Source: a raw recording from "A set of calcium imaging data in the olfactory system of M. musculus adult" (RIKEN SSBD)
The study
In vivo two-photon GCaMP imaging of the adult mouse olfactory system (sensory neuron cell bodies, their axon terminals in glomeruli, and mitral/tufted cells), comparing activity during nasal airflow and during odors at several dilutions.

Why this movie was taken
One of a series of odor trials. The mouse is living and tracheotomized, with artificial sniffing, one cycle per 0.6 s (inferred). The field is olfactory bulb; GCaMP3 is in mitral/tufted cells (dendrites in glomeruli, inferred). Odor: triethylamine 1:100 (dilution inferred from the file name). Stimulus times are not recorded; onset at about 55 s is inferred from other sampled trials, offset unknown. Both panels show the same 509 x 509 µm field. Left: gray fluorescence. Right: dF/F against the mean of 48-53 s (black no change; red, yellow, white increasing; blue, cyan decreasing), blurred, detector offset not subtracted. 88 frames, 0.429 s apart, 3-frame running mean, 39.9 to 77.3 s of an 81 s recording. No motion or bleaching correction; single sniffs are not resolved and fast flicker or banding may be aliasing.

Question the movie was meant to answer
Does fluorescence in this field change around the odor period, and if so where, in which direction and for how long?

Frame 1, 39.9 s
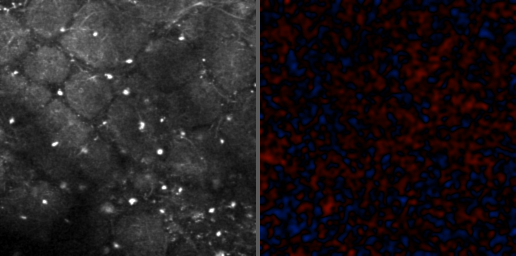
Mitral and tufted cells, the output neurons of the olfactory bulb, each send a primary dendrite into a glomerulus, where it branches into a tuft. There it receives glutamate from sensory axons that, as known from other work, mostly share one odorant receptor type. Here the tufts carrying GCaMP3 fill rounded, faintly textured glomeruli, separated by darker borders where unlabelled periglomerular cells and glia probably lie. Thin processes crossing between them are probably dendrites; the compact bright spots could be labelled profiles or autofluorescent material, and a still frame cannot tell.

When tuft calcium rises through synaptic input and spiking, GCaMP3 brightens; inhibition from local interneurons can lower calcium below its resting level. Sensory neurons also respond to airflow itself, so artificial sniffing may keep these tufts tonically active. Triethylamine, a volatile amine, will test which glomeruli are excited or suppressed against that background.

For now the network appears to be in its pre-odor state, about 15 s before the inferred onset. Changes relative to the later baseline are weak, mixed in sign and finely scattered, and none fills the outline of a glomerulus, so no coordinated tuft response stands out. The slight diffuse excess across part of the field could be slow drift or bleaching as easily as activity.

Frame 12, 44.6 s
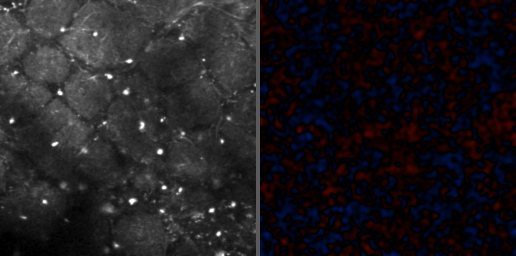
The mitral and tufted tufts remain in their pre-odor state, with only small calcium fluctuations, but several of these already take the outline of single glomeruli. Over a faintly textured glomerulus right of centre, GCaMP3 slips a few percent below baseline from about 42 s, stays low through 44.2 s and has mostly recovered by 44.6 s. The dim lower-left glomerulus dips briefly at 42.9 s, and tufts beside the fibre bundle in the upper right rise at 41.2 s and fall at 43.3 to 43.8 s. Each patch moves on its own schedule, so uneven airflow-driven input or local inhibition could explain them better than a shared brightness change. They are weak, though, and a sniff sampled too slowly, or a change in overlying blood flow, could look similar.

The diffuse excess noted earlier has gone, and by 43.8 s much of the field sat slightly below the later baseline before returning to a mixture. That up-and-down course argues against bleaching as the main cause and fits slow shared fluctuation better. The compact bright spots hold steady, as expected of autofluorescent material or silent profiles. Any odor response will have to exceed this background in size, duration or glomerular outline.

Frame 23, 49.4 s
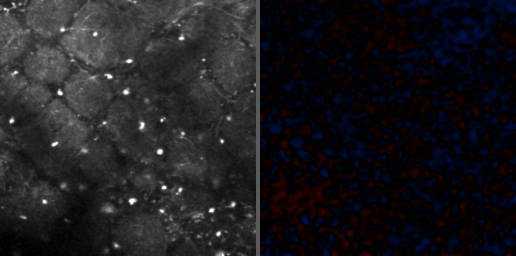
The mitral and tufted tufts are still in their pre-odor state, and local fluctuation continues in the tufts beside the fibre bundle in the upper right. GCaMP3 there had risen at 41.2 s and dipped at 43.3 to 43.8 s; it is slightly high again at 45.5 s, falls in a compact, glomerulus-sized patch from 46.3 to 47.6 s and has recovered by 48.5 s. Neighbouring tufts do not share the swing, which makes slow field-wide drift an unlikely cause. These tufts may be gaining and losing airflow-driven excitation, or periglomerular inhibition may come and go; local vessel changes remain possible.

By 49.4 s this region is again slightly low, but more diffusely, and a faint rise lies over the dim glomerulus at the lower left. That glomerulus was also slightly high at 46.3 s and low at 47.2 s, so its rise is still within the background fluctuation. The quieter map since 48.5 s partly reflects entry into the baseline window, and need not mean calmer cells.

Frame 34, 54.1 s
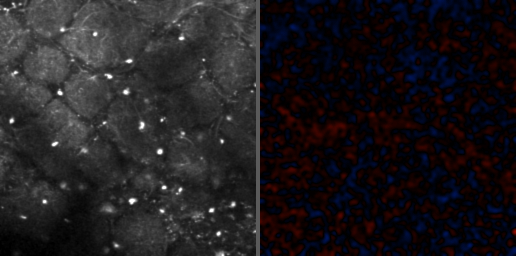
The mitral and tufted tufts still show no coordinated odor response, as expected just before the inferred onset. The dim glomerulus at the lower left swings both ways: GCaMP3 is high at 49.4 s, low at 50.2 s, high at 51.1 s, low at 51.9 s, slightly high at 52.4 s, low at 53.2 s and weakly high at 54.1 s. That repeat every 1.5 to 1.7 s matches the 1.5 s beat expected when a 0.6 s sniff is sampled every 0.429 s. The rhythm fills this glomerulus's outline, while lateral tissue movement stays well under a micrometre, so its tufts probably follow airflow-driven input; pulsatile blood flow could still be sampled into a similar rhythm.

The upper-right tufts, low at 49.4 s, are slightly high at 53.2 s, continuing their two-way fluctuation. At 54.1 s a weak rise crosses several glomeruli and their borders in a band. Line scanning through a sniff could produce this, so it is not evidence of odor-driven excitation.

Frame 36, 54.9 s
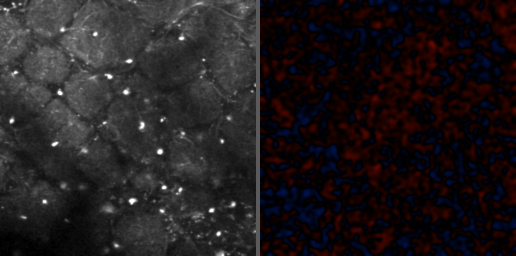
The mitral and tufted tufts reach the inferred odor onset without a clear response. GCaMP3 is slightly low over the dim glomerulus beside the upper-right fibre bundle at 54.1 and 54.5 s. By 54.9 s it is weakly raised there and through the centre of the field. This could be the first calcium entry driven by triethylamine, or simply a stronger phase of airflow-driven input. The second is safer for now, because the rise is no larger than earlier fluctuations, crosses glomerular borders and is clear in only one frame. Odor-driven excitation should instead persist and settle into the outlines of particular glomeruli.

The lower-left glomerulus goes the other way, from weakly high at 54.1 s to low at 54.9 s. That continues its 1.5 to 1.7 s alternation, so the dip need not mean odor-evoked inhibition. Opposite changes in the two regions argue against a uniform brightness shift, but sniff-phase sampling or pulsatile tissue movement could still produce them.

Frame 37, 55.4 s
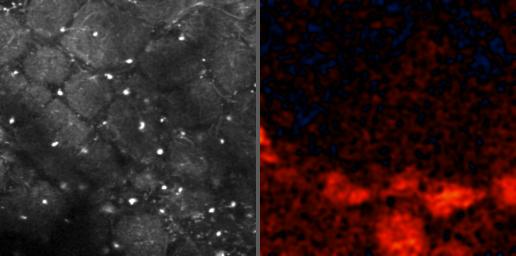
Mitral and tufted cells in several glomeruli across the lower field are now excited, with a calcium rise far above any earlier fluctuation. GCaMP3 brightens in at least six patches: the large rounded glomerulus at the bottom, the strongest patch to its upper right, two smaller neighbours and one at each side edge. Odor-driven glutamate release from sensory axons probably causes this, with triethylamine recruiting several receptor types; the timing fits the inferred onset. The compact bright spots remain as gaps within the rise, supporting static autofluorescent or silent profiles and arguing against general brightening.

A weaker rise between the patches could be out-of-focus light or modest input. The earlier faint rise at centre did not grow into a strong response there, so it was probably background. The upper tufts stay near baseline, but if lines are scanned from top to bottom, odor may have arrived mid-frame; later frames must show whether they respond.

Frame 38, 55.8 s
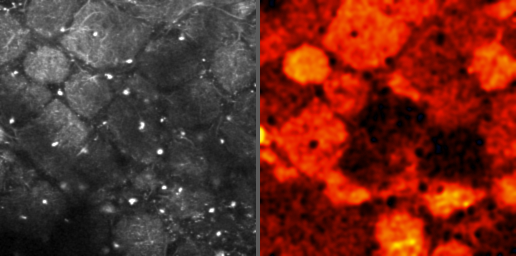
Mitral and tufted cells across most of the field are now excited, each tuft's calcium rise filling its own glomerulus. GCaMP3 brightens most in a glomerulus cut off by the left edge, about 70% over baseline, then in the small round glomerulus at the upper left, the bottom glomerulus and the patch to that one's upper right. The large upper glomerulus and its neighbours follow less strongly. Triethylamine at this concentration probably drives many receptor types, although a change in airflow could also recruit many glomeruli.

The upper tufts' sudden rise within one frame corrects the apparent lower-field preference at 55.4 s: odor probably arrived midway through a line scan, after the upper lines had been read. The 3-frame averaging stretches the rise, so the true onset may be faster.

Two central regions stay near baseline, and the dim lower-left and upper-right glomeruli rise only weakly. Those tufts may lack effective receptor input, or inhibition may offset it; no clear suppression is visible. The sharp borders between strong and silent neighbours argue against a field-wide brightness artefact.

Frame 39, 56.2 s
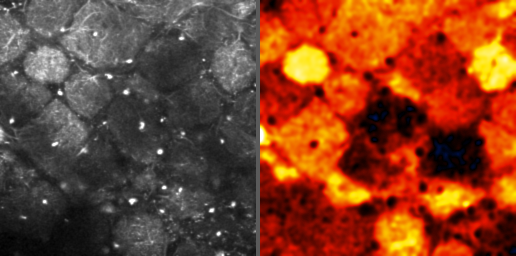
Calcium in the mitral and tufted tufts is still climbing, and the glomeruli are separating by response strength. GCaMP3 rises most in the glomerulus at the left edge, about 120% above baseline, followed by the small round one at the upper left and the one near the right edge; these last two now overtake the bottom glomerulus, where the increase is slower. Stronger receptor input or more sustained firing could explain the lead, although the lower lines probably caught the odor earlier and the 3-frame mean still stretches the upper rise. A thin process leaving the right-edge glomerulus brightens with it, probably a dendrite of the same active cells.

The two central regions diverge from their neighbours: the right one has slipped back to baseline with scattered specks below it, while the left one keeps a few percent of excess with only isolated low specks. This could be the start of lateral inhibition through periglomerular and short-axon cells, or loss of airflow-driven input, but the change must continue and fill an outline to count as suppression. The dim upper-right glomerulus rises modestly, so its tufts are recruited, if weakly.

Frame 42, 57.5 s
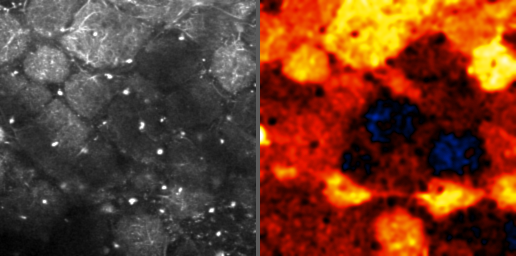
The mitral and tufted tufts pass from a shared onset into different time courses: some glomeruli stay excited while others fade or fall below baseline. The small round upper-left glomerulus peaks at 56.7 s and loses almost half its rise by 57.5 s, and the large weaker glomerulus below it loses more than half, whereas the right-edge glomerulus loses only about a fifth and the large upper one climbs by 56.7 s and holds. The two lower bright patches also persist, but the dim upper-right glomerulus and the tufts below it lose most of their modest rise. Because the same indicator gives both courses, its decay alone cannot explain the difference. Receptor adaptation or growing local inhibition could end the transient responses, while stronger input sustains others.

The right central dip has deepened over the past second into a glomerulus-sized patch about 6% below baseline, and the left one follows more weakly. This now supports real suppression, probably through interneurons, though lost airflow drive remains possible. Fading out-of-focus light from neighbours may partly unmask it.

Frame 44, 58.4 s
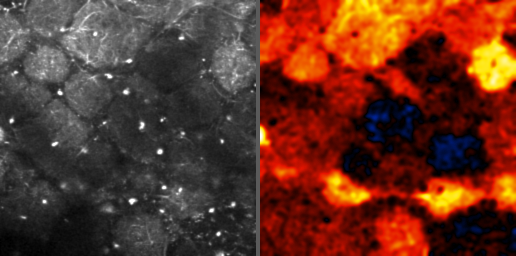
Mitral and tufted tufts now sort into faster and slower faders. GCaMP3 falls from 57.5 to 58.4 s in the large upper glomerulus, the small round upper-left one, the bottom one and the weakly excited tufts along the left. The right-edge glomerulus and the two strong lower patches lose less than a tenth. The large upper glomerulus's response therefore lasts longer than that of the upper-left one without being sustained. Continuing receptor input probably maintains the brightest tufts, while adaptation or inhibition trims the others. Because odor offset is unknown, the fading could also follow odor removal, with the slow faders outlasting it.

The two central dips persist in the same places without clearly deepening, so suppression looks more like a plateau than a fluctuation. A third region, in the lower right below the strong patch, spreads from specks to a broader weak dip. Interneuron inhibition could extend there, but this dim, spot-rich tissue is also sensitive to slight movement.

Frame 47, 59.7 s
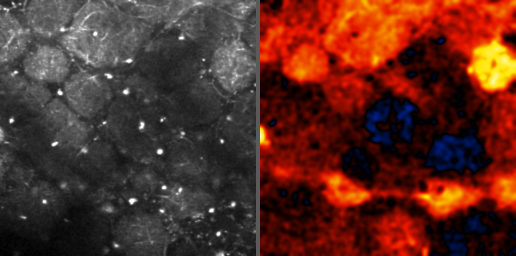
Excitation is now fading in nearly all the responding mitral and tufted tufts. The two strong lower patches lose brightness by 59.2 s, and the right-edge glomerulus, though still among the strongest, has lost about a quarter of its peak 3 s after the rise. That decline is slow, so GCaMP3 decay alone is unlikely to set it and these tufts probably still receive input or keep firing. The large upper and bottom glomeruli continue to fall, while the small round upper-left one, which dropped early, has levelled off near 40% of its peak. An early transient followed by a plateau there, against a steady run-down at the right edge, fits adaptation or inhibition of differing strength, though odor removal remains possible for the fading tufts.

The right central dip keeps its outline as nearby excitation weakens, the left central one fills in slightly, and a smaller dip appears in specks above the left strong patch. Sustained interneuron inhibition could explain this, with fading out-of-focus light unmasking part of it. The dim lower-left tufts return close to baseline, with only specks below it, so suppression there is unproven.

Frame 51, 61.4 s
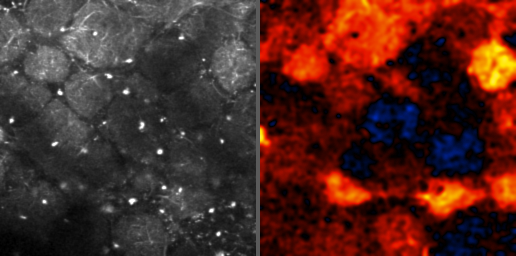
Excitation keeps ebbing in the mitral and tufted tufts while the suppressed areas consolidate, so the two groups still hold opposite states about 6 s after the rise. GCaMP3 in the right-edge glomerulus runs down with flicker, from about 83% above baseline at 59.7 s to 66% at 61.4 s, too gradual to mark the end of its response. The large upper glomerulus also declines slowly, whereas the small round upper-left one stays close to its plateau. The two strong lower patches fade only slightly, so continued receptor input remains the likeliest support for these tufts.

The left central dip fills in from 60.5 s and now covers a patch like the right one's, although it stays shallower, and the right dip deepens a little. Steady interneuron inhibition or reduced airflow drive would predict such persistence. The dim upper-right glomerulus, weakly excited earlier, develops small below-baseline patches that recur in place; its tufts may be turning from excitation to mild suppression, though fading out-of-focus light could contribute. The lower-left tufts only flicker around a slight excess.

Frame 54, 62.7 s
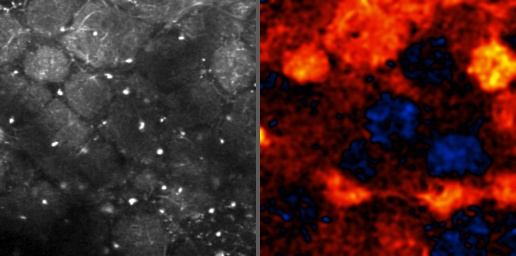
Suppression of the mitral and tufted tufts is becoming deeper and more complete within particular glomeruli, while excitation around them slowly runs down. The right central dip loses its internal gaps and becomes a continuous, rounded patch by 62.7 s, falling from about 6% to 9% below baseline; the left central one also fills in but deepens little. More of each tuft is therefore below baseline, probably under steady interneuron inhibition or reduced airflow drive, with fading stray light from neighbours perhaps adding to the depth. The weakly excited tissue that still surrounds them argues against bleaching or a field-wide fall.

The dim upper-right glomerulus's small patches now spread across most of its outline, although its average is barely below baseline. This is consistent with a biphasic response, weak excitation then mild suppression, without yet proving it. The lower-left tufts dip as specks at 62.3 s and less so at 62.7 s, which still fits their earlier fluctuation.

The strong lower patches and bottom glomerulus fade further. The right-edge glomerulus remains the strongest about 7 s after the rise, so its input has probably not ended.

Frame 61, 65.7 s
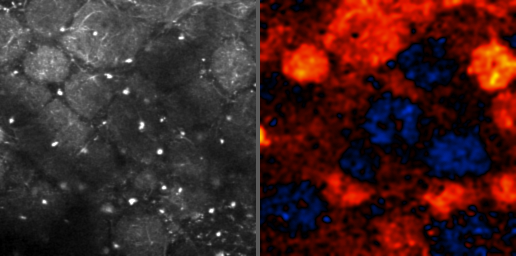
The dim lower-left glomerulus now joins the suppressed group, about 8 to 10 s after the odor rise. Its mitral and tufted tufts dip only as specks until 63.5 s. GCaMP3 then falls across connected patches at 64.0 s, returns to baseline at 64.4 s, and falls over most of the outline from 64.8 to 65.7 s. The 1.5 s alternation therefore continues, but around a sinking mean: its high phases, once above baseline, now barely reach it. With its weak early rise, this suggests a biphasic response: slowly building interneuron inhibition, or waning receptor input, probably takes its calcium below baseline while leaving the airflow rhythm intact. Fading stray light may unmask this dip but cannot create it while neighbouring tufts remain above baseline.

The small dip above the left strong patch rounds into a compact glomerular outline, and the upper-right dip becomes better connected. The central dips persist without clearly deepening. Both strong lower patches lose their brightest cores, while the right-edge glomerulus declines less, so excitation is running down unequally.

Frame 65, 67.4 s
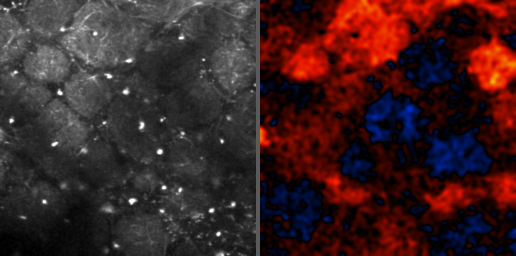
Excitation runs down unequally in the mitral and tufted tufts about 12 s after the rise, and in the last frame begins to drop faster, while suppression holds. Between 66.1 and 67.4 s GCaMP3 fades in the two strong lower patches and the bottom glomerulus. The lower right-edge patch keeps its level until 67.0 s and then loses almost half of it by 67.4 s, and the small round upper-left glomerulus leaves its long plateau in the same frame. The right-edge glomerulus barely changes, and the large upper one only flickers. The flicker in excited glomeruli repeats about every 1.5 s, the beat expected of sniffing sampled slowly, so their tufts probably still follow each sniff.

The right central dip keeps its outline and depth although the excited patch beside it dims. If fading stray light were its main cause it should deepen, so this favours a steady loss of calcium in its own tufts. The weak 1.5 s rhythm that both central glomeruli showed before the odor is no longer detectable, as expected if inhibition or weakened receptor input has cut them off from airflow drive.

The lower-left dip weakens at 66.1 s but is connected again from 66.6 s. Its fluctuation continues around a lowered mean, making suppression there real but less steady than in the central tufts.

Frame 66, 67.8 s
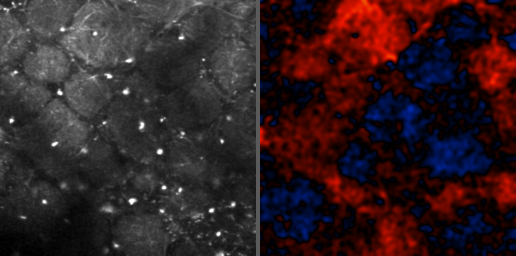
Excitation drops abruptly in the mitral and tufted tufts across the field, ending the slow run-down of the past several seconds. In a single frame the right-edge glomerulus loses its bright core and more than half its remaining rise, and the left-edge and small round upper-left glomeruli, the latter the steadiest responder since its early transient, do the same. The large upper one falls less. The upper-right dip fills in, and a second dip appears above it, beside the fibre bundle.

Glomeruli with different response histories fall together, so a shared loss of drive, perhaps odor removal or a change in airflow, is likelier than separate adaptation in each. The lower right-edge patch and the bottom glomerulus had already dropped a frame earlier, and the right strong patch loses a further third now. If odor ended mid-scan, the later-read lower lines should show it first, so this order fits. The bottom glomerulus rises slightly in this frame and sniff-phase flicker is superimposed, so the exact moment is uncertain. A paired rise and dip around the bright spot at the large upper glomerulus's edge hints at slight tissue movement too. If odor drive has ended, the fall must persist.

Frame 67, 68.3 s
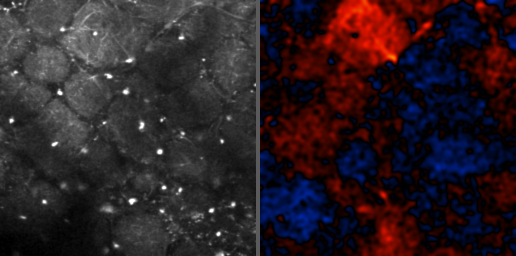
The shared loss of excitation persists in the mitral and tufted tufts, meeting the test set in the last note. GCaMP3 falls further in the right-edge glomerulus, both strong lower patches fade, the right one nearly to baseline, and the lower right-edge patch loses its bright core. A drop in odor-driven receptor input, probably odor removal or an airflow change, now fits better than sniff-phase banding, which should have reversed by now.

The left central dip lifts at the same time: over two frames its tufts go from about 5% below baseline to slightly above it, as if inhibition there were released with the drive that recruited it. The right central, lower-left and small dip above the left strong patch persist, and weak below-baseline patches spread through the tissue above the right one, so recovery is glomerulus-specific.

The large upper glomerulus stays excited and the bottom one keeps a core. Bright edges at the upper glomerulus's border spot and along the nearby fibre bundle suggest slight movement or a focus shift, which may contribute to these differences.

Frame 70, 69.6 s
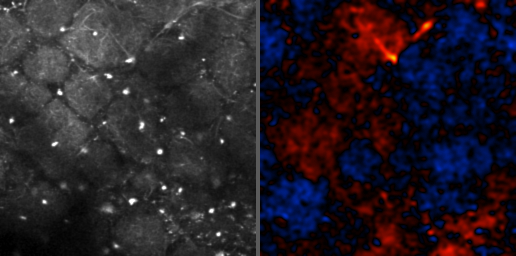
Mitral and tufted tufts continue to lose odor-driven excitation, and individual glomeruli now swing past their pre-odor calcium level in both directions. The left central glomerulus, suppressed throughout the response, goes above baseline by 68.7 s, about 4% over, and a weak excess remains at 69.6 s. Release from inhibition, or recovered airflow input, could explain this rebound. The right central, lower-left and small dip above the left strong patch stay low, so the release is not general.

The right-edge glomerulus goes the other way, from weakly excited at 68.3 s to slightly below baseline by 69.6 s. The right strong patch, the tufts beside the fibre bundle and the upper-left edge, all excited earlier, are further below baseline. Lingering interneuron inhibition could explain this undershoot, as could receptor neurons that respond less to airflow just after the odor. The small round upper-left glomerulus nears baseline, the bottom one loses most of its core, and the large upper one declines with flicker.

GCaMP3 also rises in the spot-rich lower right by 69.1 s and stays high. Late tuft excitation is possible, but sharp rises along a process in the large upper glomerulus and along the fibre bundle suggest a small focus shift, which could also exaggerate the dips.

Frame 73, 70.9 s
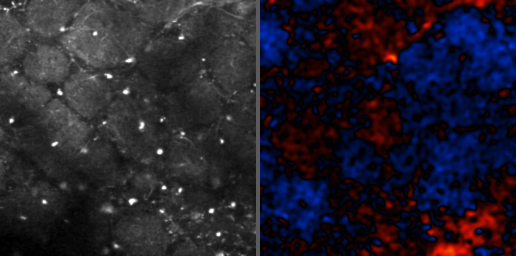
Post-odor undershoot deepens in the mitral and tufted tufts of the upper right. From 70.4 s GCaMP3 falls further in the right-edge glomerulus, reaching about 9% below baseline at 70.9 s, and in the tissue beside and below the fibre bundle, where the dip is nearly continuous. The upper-left edge also deepens. Lingering inhibition still fits, perhaps with reduced airflow drive. The sharp rises along the process and bundle weaken meanwhile, so a growing focus shift is a less likely cause.

The suppressed glomeruli have parted company. The left central one, the oval glomerulus at the centre, keeps a weak excess within its outline, more than 2 s after it rose above baseline, so its rebound is not a single-frame flicker. The right central and lower-left dips fluctuate without a lasting change, and the smaller dip above the left strong patch eases only slightly. Whatever held these tufts down during the odor is released in one glomerulus and outlasts it in the others.

The large upper glomerulus resumes its decline. The lower-right rise strengthens in spot-rich tissue, so late excitation and local movement remain unresolved.

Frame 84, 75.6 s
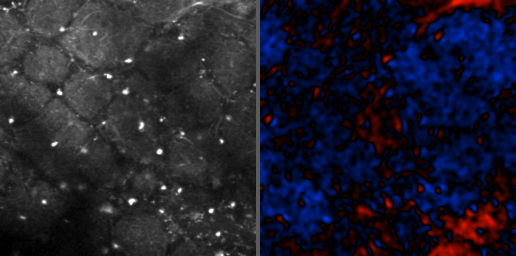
Odor-driven excitation has largely run out in the mitral and tufted tufts, and below-baseline calcium now extends beyond the upper right. The large upper glomerulus and the weakly raised tufts on the left lose most of their excess by 71.7 s, the small round upper-left glomerulus dips below baseline, and by 75.6 s much of the left side is slightly low. The upper-right undershoot persists, about 6 s after it began. Lingering inhibition or reduced airflow drive could explain this, but such a broad, weak fall also fits slow drift or bleaching.

The oval left central glomerulus behaves differently: its excess weakens by 72.6 s, refills its outline from 73.4 to 74.7 s, then fades. Its tufts keep returning above baseline, as release from inhibition or renewed airflow drive would predict. The right central dip becomes shallower by 72.1 s but never clears, and the lower-left dip refills and thins repeatedly around a low mean.

From 73.4 s, paired rises and dips flank static bright spots because the tissue has drifted sideways by nearly a micrometre. The lower-right rise was already present before that drift and stays level through it, so drift alone does not explain it, although a focus change still could.

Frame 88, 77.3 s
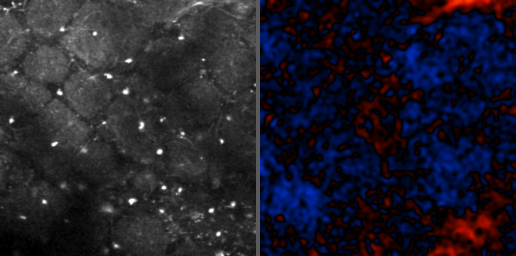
The mitral and tufted tufts end the record close to their pre-odor state, with the upper-right undershoot beginning to ease. By 77.3 s the dip in the right-edge glomerulus and beside the fibre bundle is shallower and more broken, though still below baseline about 8 s after it began. Waning inhibition, or sensory neurons recovering their airflow response, could explain this; a brief spike afterhyperpolarization would hardly last so long. The left side also drifts back toward baseline, which argues against bleaching as the main cause of its fall.

The oval left central glomerulus refills its outline at 76.4 to 76.9 s, then thins again to about baseline. Its rebound is thus not steady but comes and goes, and a fluctuating drive, perhaps airflow sampled slowly, probably rides on it. The right central dip persists. The lower-left dip thins at 76.9 s and is compact and deep at 77.3 s, so its alternation continues around a lowered mean and recovery there is unproven.

The rises along the bundle and in the spot-rich lower right persist, so slight tissue movement still limits how far these weak late differences can be read as calcium.

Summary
Mitral and tufted cells extend dendritic tufts into glomeruli, where sensory axons excite them and local interneurons can inhibit them. GCaMP3 reports the resulting tuft calcium. Until 54.9 s these tufts showed only weak fluctuations, some repeating every 1.5 s, the beat expected of a 0.6 s sniff sampled slowly. At 55.4 s calcium rose sharply in lower glomeruli, and by 55.8 s across most of the field; odor arriving mid-scan probably explains the order. Responses then diverged. The small round upper-left glomerulus peaked at 56.7 s, lost half its rise within a second and held a plateau until about 67 s, while the right-edge glomerulus ran down steadily. Two central glomeruli fell below baseline by 57.5 s, and the upper-right and lower-left ones followed after weak early rises. From 67.4 to 68.3 s most remaining excitation fell together, probably because odor drive or airflow changed. The left central glomerulus then rebounded above baseline, the right-edge one undershot, and most excitation had gone by 72 s. Receptor input with uneven inhibition or adaptation could produce these courses.

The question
The movie answers this largely. Fluorescence clearly changes near the inferred onset: increases start at 55.4 s, fill many glomeruli by 55.8 s and last from a few seconds to about 12 to 13 s. Decreases occupy separate glomeruli; the central pair is plain at 59.7 s and still present at 67.8 s, amid excited neighbours, which argues against bleaching or a field-wide artefact. Two other trials of the same odor repeat the pattern: their response maps correlate with this one at 0.9 or above, with the same central suppression. Late decreases continue to 77.3 s, but sideways drift of nearly a micrometre makes those weak differences less secure. Without stimulus times or an air-only control, the trials cannot prove that triethylamine caused the changes or that the fall from 67.4 s marks odor removal, and the unsubtracted offset makes amplitudes unreliable.

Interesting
1. Suppression fills whole glomeruli beside excited ones (59.7 s). The central pair's weak sniff-rate rhythm, present before the odor, disappears during it and returns afterwards in all three trials, so these tufts probably lose airflow-driven activity. Other work reports odor-evoked suppression of ongoing activity in about a third of mitral and tufted cells (PMC6597857). I am confident of the decrease, not whether interneurons or weaker receptor input cause it. Imaging sensory terminals in the same glomeruli, then blocking GABA receptors locally, would separate these.

2. Glomeruli keep different time courses until a nearly shared fall at 67.4 to 68.3 s. The small round upper-left glomerulus is about 46% above baseline at 59.7 s here but about 100% in the other two trials, while the right-edge one is much the same in all three. Its duration is thus not a fixed property of its receptor; adaptation, inhibition or odor delivery may vary. I am fairly sure of the courses, less of the cause. Recorded odor concentration and varied pulse lengths would test this.

3. When the drive falls, glomeruli overshoot in opposite directions: the right-edge one goes from strong excitation to undershoot, and the left central one from suppression to a weak rise (68.7 s). Both occur in all three trials. Lingering inhibition and rebound after release from it could explain these. I am fairly sure of both reversals and unsure of the mechanism, given possible focus change. Motion-corrected, sniff-locked repeats with an air-only control would test it.

